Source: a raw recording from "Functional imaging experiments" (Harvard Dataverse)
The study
Two-photon imaging of 27 tethered Drosophila, each expressing GCaMP6s and tdTomato in one mushroom body output neuron type (MBON03, MBON04 or MBON22). Each fly has five 5-minute trials: alone, before, during, after-1h and after-2h. Flies were single-housed, group-housed, or single-housed with no second fly introduced (inferred from file labels).

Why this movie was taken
It is epoch 4 of 5, 1 h after epoch 3, from an adult female inferred to be single-housed and never given a second fly; the fly's first trial is its control. She is head-fixed on an air-supported ball; walking is not shown and there is no timed stimulus. One plane of MBON22 (MBON-calyx) neurites appears in three panels of the same field. Top, green: GCaMP6s (calcium). Middle: GCaMP6s dF/F, black (0 or less) through purple and orange to pale yellow (1.5 or more); F0 is each pixel's 20th percentile in this movie, with dim pixels damped. Bottom, magenta: tdTomato, a calcium-insensitive structural marker. 300 frames, 1.00 s apart, each the mean of 8 raw frames; 0.386 µm/pixel, orientation unknown. Rigidly aligned on tdTomato and smoothed, with edges filled by reflection. Focal drift, deformation and bleaching are uncorrected, so changes shared with tdTomato may not be calcium. The authors excluded the first minute because of a possible effect of scan onset.

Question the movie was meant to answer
Does calcium signal in MBON22 neurites change over 5 minutes in a fly left alone, and if so when, where, and independently of tdTomato?

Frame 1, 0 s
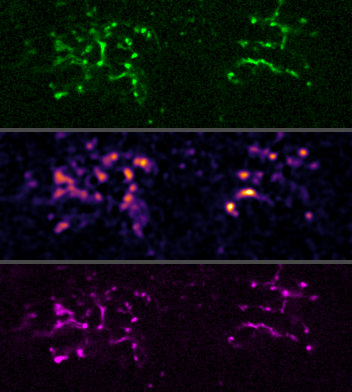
MBON22 is an atypical mushroom body output neuron. From other work, its dendrites lie in the calyx, the pedunculus and the lateral horn, and its terminals reach the crepine on both sides of the brain (PMC4273437). In the calyx, projection neurons carrying odour and other sensory information synapse onto Kenyon cell dendrites. Which part of the neuron is imaged here is not stated. Depolarization opens voltage-gated calcium channels, and calcium also enters through some receptors and leaves stores. GCaMP6s reports that rise with a decay of around a second or more, so it blurs single spikes. With no companion and no timed stimulus, this trial probes spontaneous activity, which could follow arousal, unseen walking or internal state.

The neuron begins with calcium apparently above its own low baseline in many places. Two separated groups of thin branches and bouton-like swellings are in the plane, and dF/F is raised in both. The rise is uneven: it is strongest in one stretch of a long neurite and a nearby swelling, while the rest of that neurite stays low. tdTomato fills both portions, so the pattern is not simply the amount of neurite present. One frame cannot separate local calcium from slight focal shift, later bleaching or scan onset.

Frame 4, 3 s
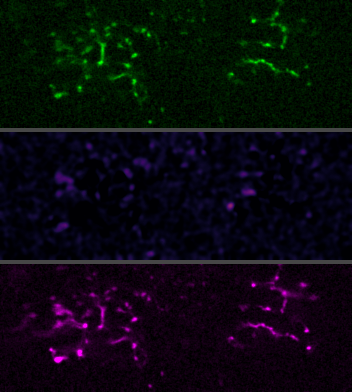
MBON22 probably loses a widespread calcium elevation over these 3 s, because GCaMP6s falls even where tdTomato does not. The long neurite's middle and the upright neurite in the other group each lose about a fifth of their GCaMP6s while tdTomato stays level, and a large lower swelling loses more than a quarter with little tdTomato change. This pace fits GCaMP6s decay after a depolarization has ended, with pumps and exchangers presumably clearing calcium. Decline in both groups at once suggests a common drive ending rather than independent local events, but its onset was before recording or at scan start.

Focus adds to the fall in places. The long neurite's end and the curled branch beside it also lose about a third of their tdTomato as the tissue shifts slightly between 1 and 2 s, so their steep drop in dF/F overstates any calcium change. Bleaching is unlikely to explain losses this fast while tdTomato persists. A response to scan onset, such as to the laser light, remains possible.

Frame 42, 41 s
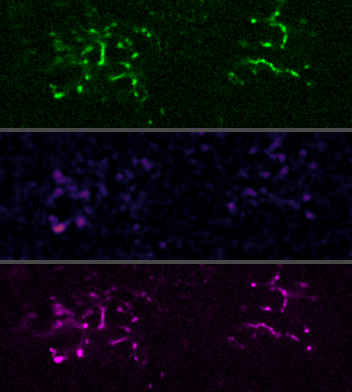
MBON22 probably passes through a calcium trough and then recovers across its arbor. GCaMP6s keeps falling until about 5 s, stays low to about 15 s, then climbs within a few seconds and holds a higher level from about 20 s to 41 s. When the tissue sits in nearly the same position, signal in the long neurite's middle, the upright neurite, the forked neurites and the lower swellings is about 25–45% higher near 33 s than at 6 s, with tdTomato within about 10%. A shared input returning after a pause could do this by opening calcium channels throughout the neuron. A slow response to the start of scanning could also do it, since all of this lies in the first minute.

Brief brain movements ride on top. The long neurite's end and the curled branch brighten in both markers near 9, 19, 28 and 34 s, so those peaks mostly reflect focus.

By 41 s the long neurite's end has faded, but the large lower swelling and its neighbour remain raised with unchanged tdTomato, so calcium probably stays up there.

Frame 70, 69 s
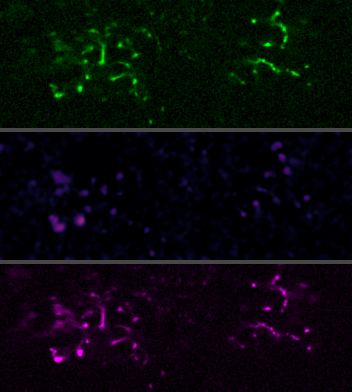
The neuron's branches begin to part ways in calcium level, while the brain moves sharply once. The lower swellings and forked neurites reach a peak near 48–50 s, and the lower swellings remain high at 69 s. The long neurite's middle and the upright neurite instead dim from about 62 s, and by 65 s they are about a fifth or more below their 38 s level at nearly the same tissue position, with tdTomato down by under a tenth. One drive shared by the whole arbor would not give this. Either input reaches these branches unequally, or more than one labelled cell lies in the plane.

At 61 s the brain probably jumps through the imaging plane and is almost back a second later. The long neurite's end, the curled branch and the outer swellings of that group brighten steeply in both markers, while the upper branch dims in both. A partial version occurs at 44–45 s. The 61 s peak in dF/F is therefore poor evidence that MBON22 fired.

No sustained arbor-wide activity builds after the first minute, when a scan-onset effect should matter less.

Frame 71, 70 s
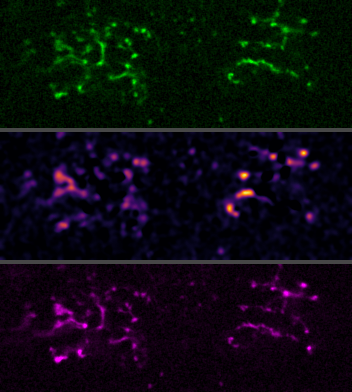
The fly's brain probably shifts abruptly relative to the imaging plane again, so most of this jump in dF/F need not mean that MBON22 fired. Within 1 s, the end of the long neurite and the small curled branch near it become clear in both GCaMP6s and tdTomato, as do a cross-branch and swellings farther along that group, much as at 61 s. In the same second, an upper stretch of branch fades in GCaMP6s and partly in tdTomato. Forked neurites in the other group also become sharper in tdTomato. From other work, twitches of a head muscle beside the brain or regular proboscis movement can make a fly's brain throb during imaging (PMC12648594), though neither is visible here.

Some calcium entry may accompany the shift: one swelling beside the long neurite has strong GCaMP6s but weak tdTomato. However, it looked similar at 61 s, and the middle of that neurite dims in both markers, so nothing points to strong arbor-wide depolarization. The large lower swelling stays as bright as at 69 s in both markers, so its raised calcium neither follows nor is altered by the movement.

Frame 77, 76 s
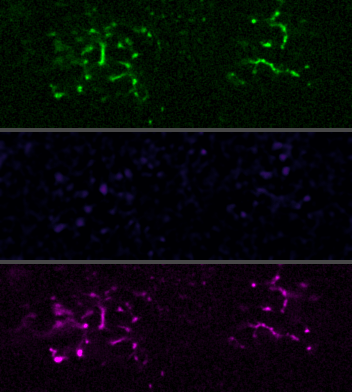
The brain probably relaxes back towards its earlier position in the imaging plane, while calcium probably falls in the lower swellings. The return takes about 3 s: dF/F eases at 71 s, drops steeply at 72 s and is low by 73 s. The long neurite's end, the curled branch and the outer swellings fade in both markers, while the upper branch lost at 70 s returns in both, so the shift was largely reversible.

Movement does not explain everything. In the other group, the large lower swelling keeps its GCaMP6s until 73 s, after most of the movement has ended, then loses about a third of it within 2 s while its tdTomato changes by only a few percent. The forked neurites fall with it. A neighbouring swelling rises to a brief peak at 73–74 s before easing, with level tdTomato. Over the same seconds the long neurite's middle and the upright neurite brighten as they return to focus. This fits calcium being cleared from one subset of branches, probably because their input ended, rather than the whole arbor repolarizing.

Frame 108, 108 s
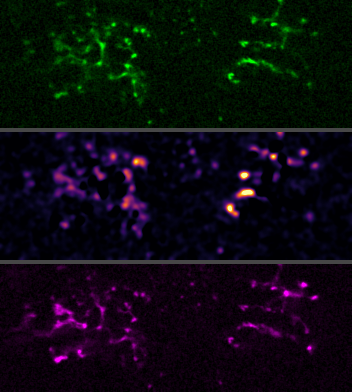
The brain probably shifts through the imaging plane twice, at about 102 s and again at 108 s, carrying many of the same MBON22 neurites into focus as at 61 and 70 s. The strong dF/F is therefore not good evidence of an equally strong calcium rise. The first visit lasts about a second and has almost ended by 103 s; the tissue then sits in its usual position until 107 s. Each time the long neurite's end, curled branch and cross-branch sharpen in both markers, while the upper branch fades. A partial shift also occurs at 83 s. Repetition fits recurrent body, gut or proboscis movement pulling on the brain, though none is visible.

The swelling beside the long neurite again has strong GCaMP6s but weak tdTomato. The long neurite's middle and the other group's upright neurite lose both markers, with no sign of arbor-wide depolarization.

A weaker rise at 85–88 s, in both groups and faded by about 90 s, partly overlaps the return from the 83 s shift. The long neurite's middle and the upright neurite are still about a tenth brighter at 88 s than at 82 s with level tdTomato, so a small shared calcium rise is possible.

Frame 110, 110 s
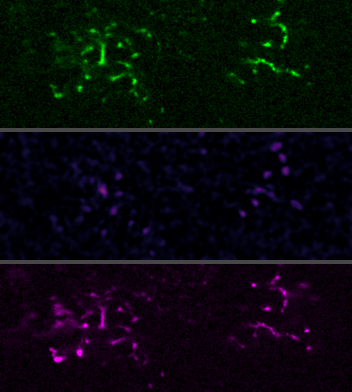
The brain probably springs back to its usual position in the imaging plane, so the collapse of dF/F by 110 s is mostly neurites leaving focus rather than MBON22 clearing calcium. At 109 s structures from both positions are visible and dF/F is lower, which could be a mid-course position or one second's average of the two. By 110 s the long neurite's end, curled branch and cross-branch have faded in both markers, and the upper branch has returned in both. From strong dF/F to near baseline in 2 s is also fast for GCaMP6s decay alone.

The swelling beside the long neurite leaves focus in both markers, so its fall cannot confirm the local calcium rise I suggested at 108 s. The long neurite's middle and an upright neurite in the other group brighten instead, with sharper tdTomato, because they return to the plane. The forked neurites lose GCaMP6s and tdTomato in about equal proportion, and the large lower swelling hardly changes in either, so no separate calcium fall is visible there this time.

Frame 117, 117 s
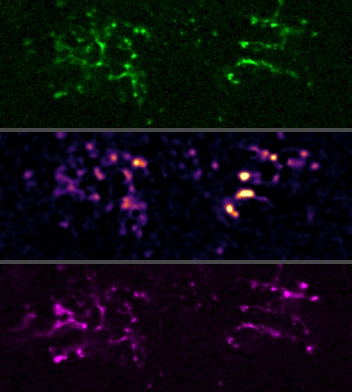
The brain probably moves through the imaging plane for a fifth clear time, so the strong dF/F at 117 s again says more about tissue position than about MBON22 firing. At 116 s neurites from both positions are visible, and by 117 s the long neurite's end, curled branch and cross-branch are clear in both markers, while the upper branch, the long neurite's middle and the other group's upright neurite fade in both. Recurrence only about 7 s after the last return fits intermittent body or gut movement, though neither is visible.

Before the shift, with the tissue still, calcium probably falls in one subset of branches. Between 110 and 115 s the two lower swellings lose about a fifth of their GCaMP6s while tdTomato holds, and the long neurite's middle, the upright neurite and the upper branch stay level. This is the second time, after 73–75 s, that these swellings have dimmed on their own.

The swelling beside the long neurite once more has strong GCaMP6s but weak tdTomato, whereas outer swellings show the reverse. This repeated mismatch could reflect stable differences in marker level or resting calcium, weakening my suggestion of local calcium rises at 70 and 108 s.

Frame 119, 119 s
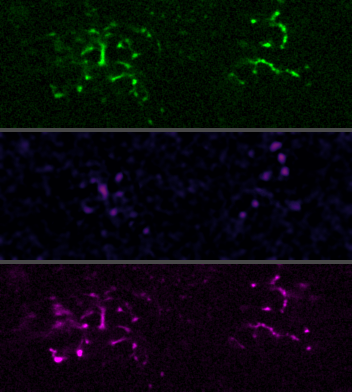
The brain probably springs back to its usual position for a fifth time, so the loss of strong dF/F is mainly neurites leaving focus, not MBON22 clearing calcium. Most of the fall occurs by 118 s, when structures from both positions are visible. By 119 s the long neurite's end, curled branch and cross-branch are lost or faint in both markers, while the beaded upper branch and the other group's upright neurite are sharp again in both. This visit lasted only 2–3 s, which fits a brief pull on the tissue whose source is still unseen.

The upper branch's beads and the upright neurite show slightly raised dF/F at 119 s. Because their tdTomato is also crisp, better focus is probably enough to explain it, though a small calcium rise is possible. The large lower swelling, in plane throughout, loses little GCaMP6s, unlike at 76 s, so this movement offers little sign of accompanying calcium entry there.

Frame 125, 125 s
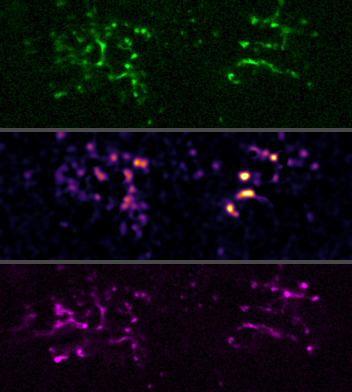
The brain probably moves through the imaging plane for a sixth clear time, so the bright dF/F at 125 s is poor evidence that MBON22 has fired. The arbor stays low until 123 s. By 124 s most of the jump has occurred, and by 125 s the long neurite's end, curled branch and cross-branch are clear in both markers, while the beaded upper branch has faded in both. The last four shifts, at about 102, 108, 116 and 124 s, are spaced 6–8 s apart. That is regular enough to suggest a repeated motor act, such as proboscis or gut movement, though four events are few and no movement of the body is visible.

The swelling beside the long neurite again outshines its tdTomato, and the outer swellings show the reverse. That the mismatch returns with each visit favours stable differences in marker or resting calcium over fresh calcium entry.

Before the shift, the long neurite's middle brightens by about a tenth at 121 s with steady tdTomato, so a small calcium fluctuation is possible. The upper beads fade by 123 s in both markers, which slight focal drift could explain.

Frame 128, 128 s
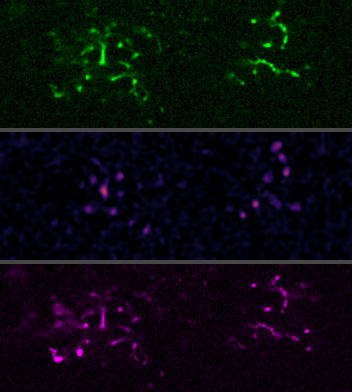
The brain probably springs back for a sixth time, and within 1 s, so the collapse of dF/F by 126 s is mainly neurites leaving focus rather than MBON22 clearing calcium. The long neurite's end and cross-branch fade in both markers while the beaded upper branch returns in both, and so large a fall in 1 s would be fast for GCaMP6s decay.

A slower, weaker rise follows. By 128 s the beads, the other group's upright neurite and a few small swellings, including one just below the long neurite, have raised dF/F. Similar structures brightened after the return at 119 s. The tissue probably keeps settling, slightly past its 126 s position: the forked neurites blur further in tdTomato, and a thin oblique branch replaces the curled one in both markers. A small calcium rise shared by both groups could add to this, but the long neurite's middle rises only weakly, so strong arbor-wide depolarization is unlikely.

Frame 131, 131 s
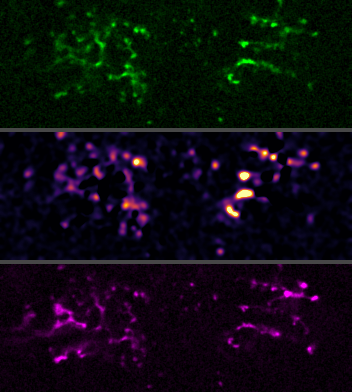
The brain probably moves through the imaging plane for a seventh clear time, and farther than on any earlier visit, so the strong dF/F at 131 s again reports tissue position more than MBON22 firing. At 129 s the upper beads and the other group's upright neurite lose their weak rise as the forked neurites begin to sharpen in tdTomato. The 128 s rise was therefore probably mostly the far end of a focal drift now reversing, though a small calcium transient is not excluded. By 130 s neurites from both positions are visible, and by 131 s the long neurite's end, curled branch and cross-branch are clear in both markers while the upper beads are much fainter.

The long neurite's middle dims strongly in both markers because it leaves the plane, so it cannot show whether the arbor depolarizes. The swelling beside it still outshines its tdTomato, as on earlier visits.

The last five shifts began about 6, 8, 8 and 6 s apart, making a bout of repeated body, proboscis or gut movement more plausible, but its source remains unseen.

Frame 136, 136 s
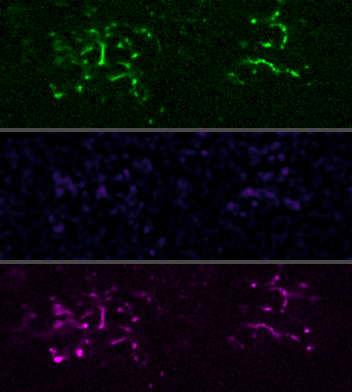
The brain probably relaxes back to its usual position for a seventh time, but slowly, so the fading dF/F again mostly reflects neurites leaving focus, not MBON22 clearing calcium. The shifted position holds through 132 s, then dF/F steps down at 133 s and declines until the arbor is near baseline at 136 s. The long neurite's end and curled branch fade in both markers while the upper branch and the other group's upright neurite sharpen in both. A gradual easing of whatever pulls on the tissue could produce this.

The smooth fall resembles GCaMP6s decay, so pace alone cannot separate calcium clearance from movement; tdTomato has to. By that test the long neurite's middle, which regains both markers together, gives no sign of a strong arbor-wide calcium fall. The large lower swelling differs: its GCaMP6s rises by more than a third between 132 and 134 s and stays up at 135 s, while its tdTomato changes by about 5%. A brief calcium entry in those branches is therefore more likely than better focus.

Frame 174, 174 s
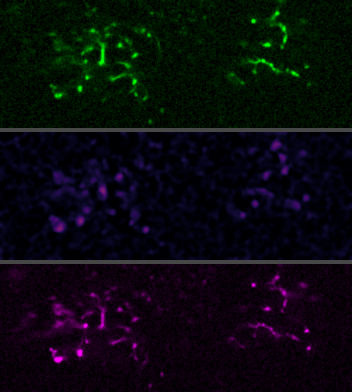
Calcium probably rises and stays up in one subset of branches, with a smaller rise across the rest of the arbor. From about 138 to 142 s the large lower swelling, its neighbour and the forked neurites climb, and they remain raised to 174 s. At matched tissue positions they are about 20–45% brighter near 146 s than at 111–114 s, with tdTomato within about 5%. An outer swelling of the other group brightens with them, so a local tilt in focus is unlikely. A sustained or repeated input could let calcium in slightly faster than it is cleared.

The long neurite's middle and the upright neurite rise by only about 10% over the same comparison, again with little tdTomato change, and they wax and wane within the interval. Part of the broad dF/F at 161–168 s is movement, because the long neurite's end brightens in both markers at 162 s and weakly at 139 and 159 s.

At 155 s dF/F looks concentrated in the lower swellings, the upright neurite's base and scattered spots. The lower swellings are high then because their calcium probably is, whereas the spot below the long neurite follows slow focal drift.

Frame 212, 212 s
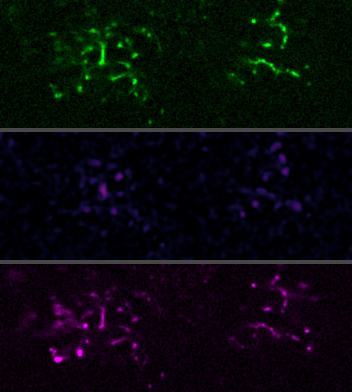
Two sets of branches change calcium independently here, so MBON22 signal in this plane probably comes from two functional units. The first set, which includes the long neurite's middle, the upright neurite and the upper beads, rises modestly at 178–184 s. It is about 10–15% brighter at 184 s than at 188 s at the same tissue position with level tdTomato, is low to 193 s, and rises again near 198 s. The second set, the lower swellings and forked neurites, stays high through 200 s while the first is low.

From about 201 s the second set falls, and by 209 s the large lower swelling has lost about 40% of its GCaMP6s with steady tdTomato. An outer swelling in the other group falls too, while the first set changes little. Pumps and exchangers probably clear calcium there after its input stops. Because each set has branches in both groups, two labelled cells are a good guess: each MBON22 has terminals on both sides of the brain (PMC4273437).

At 185–186 s the brain also jumps through the plane for an eighth clear time, which explains that peak in dF/F at the long neurite's end.

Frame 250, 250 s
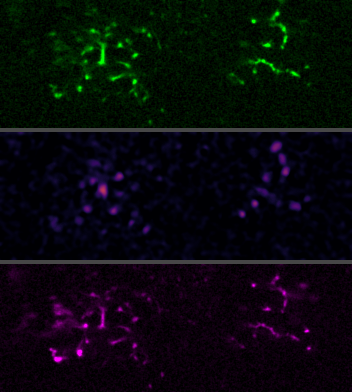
The second set of branches reaches its lowest calcium of the trial while the first set stays nearly level. The large lower swelling is at about half its 187–200 s GCaMP6s by 237–246 s, with unchanged tdTomato, and the forked neurites and an outer swelling of the other group are low with it. This is interrupted by a small rise near 217–218 s, and by 250 s the lower swellings are climbing again. Slow withdrawal and return of input to one cell would explain this better than movement, which should affect tdTomato too.

The visible dF/F peaks at 218 and 244 s have another cause. They favour the upright neurite's base, the upper beads and small swellings below the long neurite, and tdTomato shows the tissue drifting deeper at those times, much as at 128 s. The long neurite's middle rises little. The brain also flicks partly through the plane for about a second near 220 s, and more weakly at 239 and 248 s, when the long neurite's end brightens in both markers. The raised base and beads at 206–212 s may therefore owe more to focus than to calcium.

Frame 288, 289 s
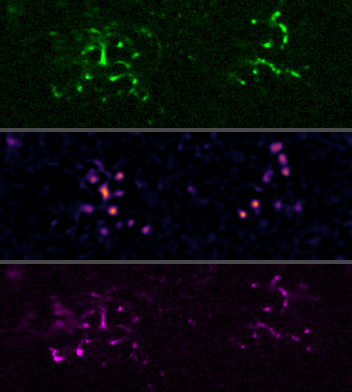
Calcium probably rises in both sets of branches at once near 255–261 s, then falls mainly in the second. At matched tissue positions the large lower swelling is about 75% brighter at 257 s than at 235 s, the forked neurites about 50%, and the long neurite's middle and upright neurite about 15%, with tdTomato within about 10%. A shared input, or internal state acting on both units, could open calcium channels together. By 263 s the large lower swelling has dropped by more than a third. It partly recovers, then from 275 s settles at its low level again. The long neurite's middle instead keeps much of its gain, so the two units part once more.

Slow movement shapes the rest. The upright neurite's base, the upper beads and small swellings below the long neurite are strong at 263 s, ease at times near 275 s, and are strong again by 289 s. A small swelling between the two groups appears in both markers at 263 and 289 s, so the tissue is probably drifting deeper into the position seen at 128 and 244 s.

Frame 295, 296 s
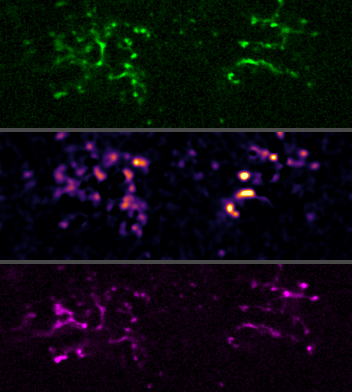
The brain probably jumps through the imaging plane for a ninth clear time, so the strong dF/F at 296 s is again poor evidence that MBON22 fired. Between 295 and 296 s the long neurite's end, the curled branch and the cross-branch become clear in both markers, the beaded upper branch fades in both, and the forked neurites sharpen in tdTomato. The long neurite's middle loses both markers as it leaves the plane. The swelling beside it again outshines its tdTomato while outer swellings show the reverse. That mismatch has returned on every clear visit, and the outer swellings share it with the lower swellings and forked neurites, so it probably marks the two units I proposed at 212 s: one with much GCaMP6s for its tdTomato, the other with little.

Before the jump, the upright neurite's base and upper beads vary weakly between 292 and 295 s as the tissue moves slightly in and out of its deeper position, so that alternation mostly reflects focus. The lower swellings stay low throughout with steady tdTomato, so their unit probably remains quiet.

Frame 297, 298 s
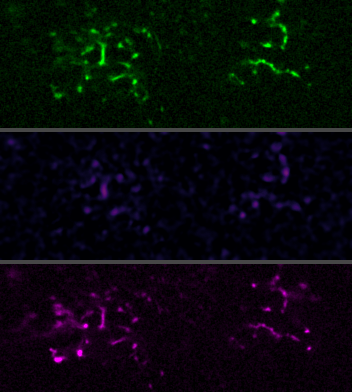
The brain probably springs back for a ninth time, so the loss of strong dF/F by 298 s is again mainly neurites leaving focus, not MBON22 clearing calcium. At 297 s structures from both positions are visible and dF/F has fallen steeply. By 298 s the long neurite's end and the cross-branch have faded in both markers, a thin oblique branch replaces the curled one, and the upper branch is sharp again. The visit lasted only 1–2 s, like that at 117 s, which fits a brief pull on the tissue.

The upper branch, upright neurite and long neurite keep weak dF/F at 298 s, but their tdTomato is also crisp, so better focus could explain it. The large lower swelling loses GCaMP6s and tdTomato in similar proportion, so no calcium fall need have happened there.

Near the trial's end, MBON22's largest dF/F jumps track movement. Its calcium has still changed on a slower scale, most clearly in the lower swellings and forked neurites, which have been low since about 275 s.

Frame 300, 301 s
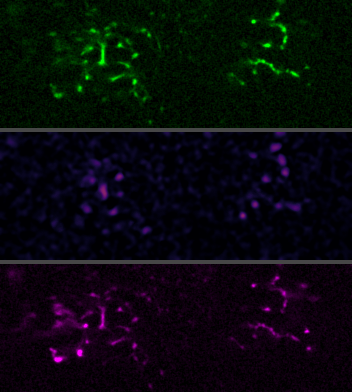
After springing back, the brain probably settles slightly past its usual position, as it did after the 126 s return, so this small rise in dF/F is weak evidence for renewed MBON22 activity. The upright neurite's base, the upper beads and a few small swellings in both groups climb from 298 to 300 s and partly ease by 301 s. Much of this set brightened at 128, 244, 263 and 289 s, while the long neurite's middle dips slightly in both markers at 300 s. tdTomato keeps nearly the same branches, so a small calcium transient could contribute, but calcium entering the whole arbor should not spare that stretch.

The trial ends without a sustained arbor-wide calcium build-up. In this fly left alone, the largest dF/F jumps follow abrupt tissue shifts also seen in tdTomato. The clearest spontaneous calcium activity is slower: the lower swellings, forked neurites and outer swellings rise and fall together over tens of seconds with steady tdTomato, while the long neurite, upright neurite and upper branch make smaller changes of their own.

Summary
MBON22 has dendrites in the calyx, pedunculus and lateral horn and terminals in the crepine on both sides (PMC4273437); which part is imaged is not stated. Depolarization should admit calcium, which pumps and exchangers then clear; GCaMP6s follows this slowly. At 0 s dF/F is high. Across both branch groups GCaMP6s falls to a trough at about 5–15 s and recovers by about 20 s with little tdTomato change.

After that, two sets of branches behave differently. The lower swellings, forked neurites and outer swellings share slow calcium changes: raised from about 20 to 73 s, low near 110–130 s, raised from about 142 to 200 s, lowest near 237–246 s, briefly raised near 255–261 s, then low. The long neurite's middle, the upright neurite and the upper beads follow a separate, smaller course.

The brain also jumps through the imaging plane nine clear times (near 61, 70, 102, 108, 117, 124, 131, 185 and 296 s), returning within about 1–6 s, with partial shifts between. These give the largest later dF/F jumps.

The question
Yes, GCaMP6s changes independently of tdTomato, but not at the brightest moments, which are movement (125 s against 76 s). The clearest change is in the lower swellings and forked neurites. At matched tissue positions they are 55–85% brighter at 194–198 s than at 211–236 s, with tdTomato within about 10%. Their calcium falls near 73–75, 105–115 and 201–209 s, and rises near 138–142 and 247–257 s, all after the first minute. The rest of the arbor changes by about 10–20% on the same test, as in the rises near 146, 184 and 257 s. The rise near 87 s is weaker. The early fall and recovery are also independent of tdTomato, but scan onset is a concern there. The early excess at 0 s in the lower swellings relative to 125 s mainly reflects their low state at 125 s, since they are as bright at 71 s. No arbor-wide build-up is sustained.

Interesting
1. Two units share the plane. After tissue position is accounted for, the two sets are almost uncorrelated after the first minute (r near 0), yet within each set the two branch groups move together (r about 0.9). The lower set has roughly a third as much GCaMP6s per tdTomato, which explains the swellings that mismatch during shifts. The same division appears in this fly's other four trials. I am confident of the two sets. The left and right MBON22 cells, each with bilateral terminals, would explain them; a second labelled cell type would too. Labelling single cells, or tracing the branches in a stack, would decide.

2. The brain movements are brief, reversible and, from 102 to 131 s, spaced 6–8 s apart. In the same fly's next trial the plane shifts about every 5–9 s for much of the first minute. Twitching of a head muscle or regular proboscis movement is known to make the brain throb (PMC12648594), but the source is unseen here. Filming the proboscis and abdomen while imaging a fast volume would test it.

3. The early fall and recovery could be a response to laser light, a sensor effect or fading arousal. It was not the same in every trial: at the start of the second trial the ratio of GCaMP6s to tdTomato rose instead, although the tissue was still settling. Varying laser power, delaying acquisition after scan onset and recording blind flies would separate these.

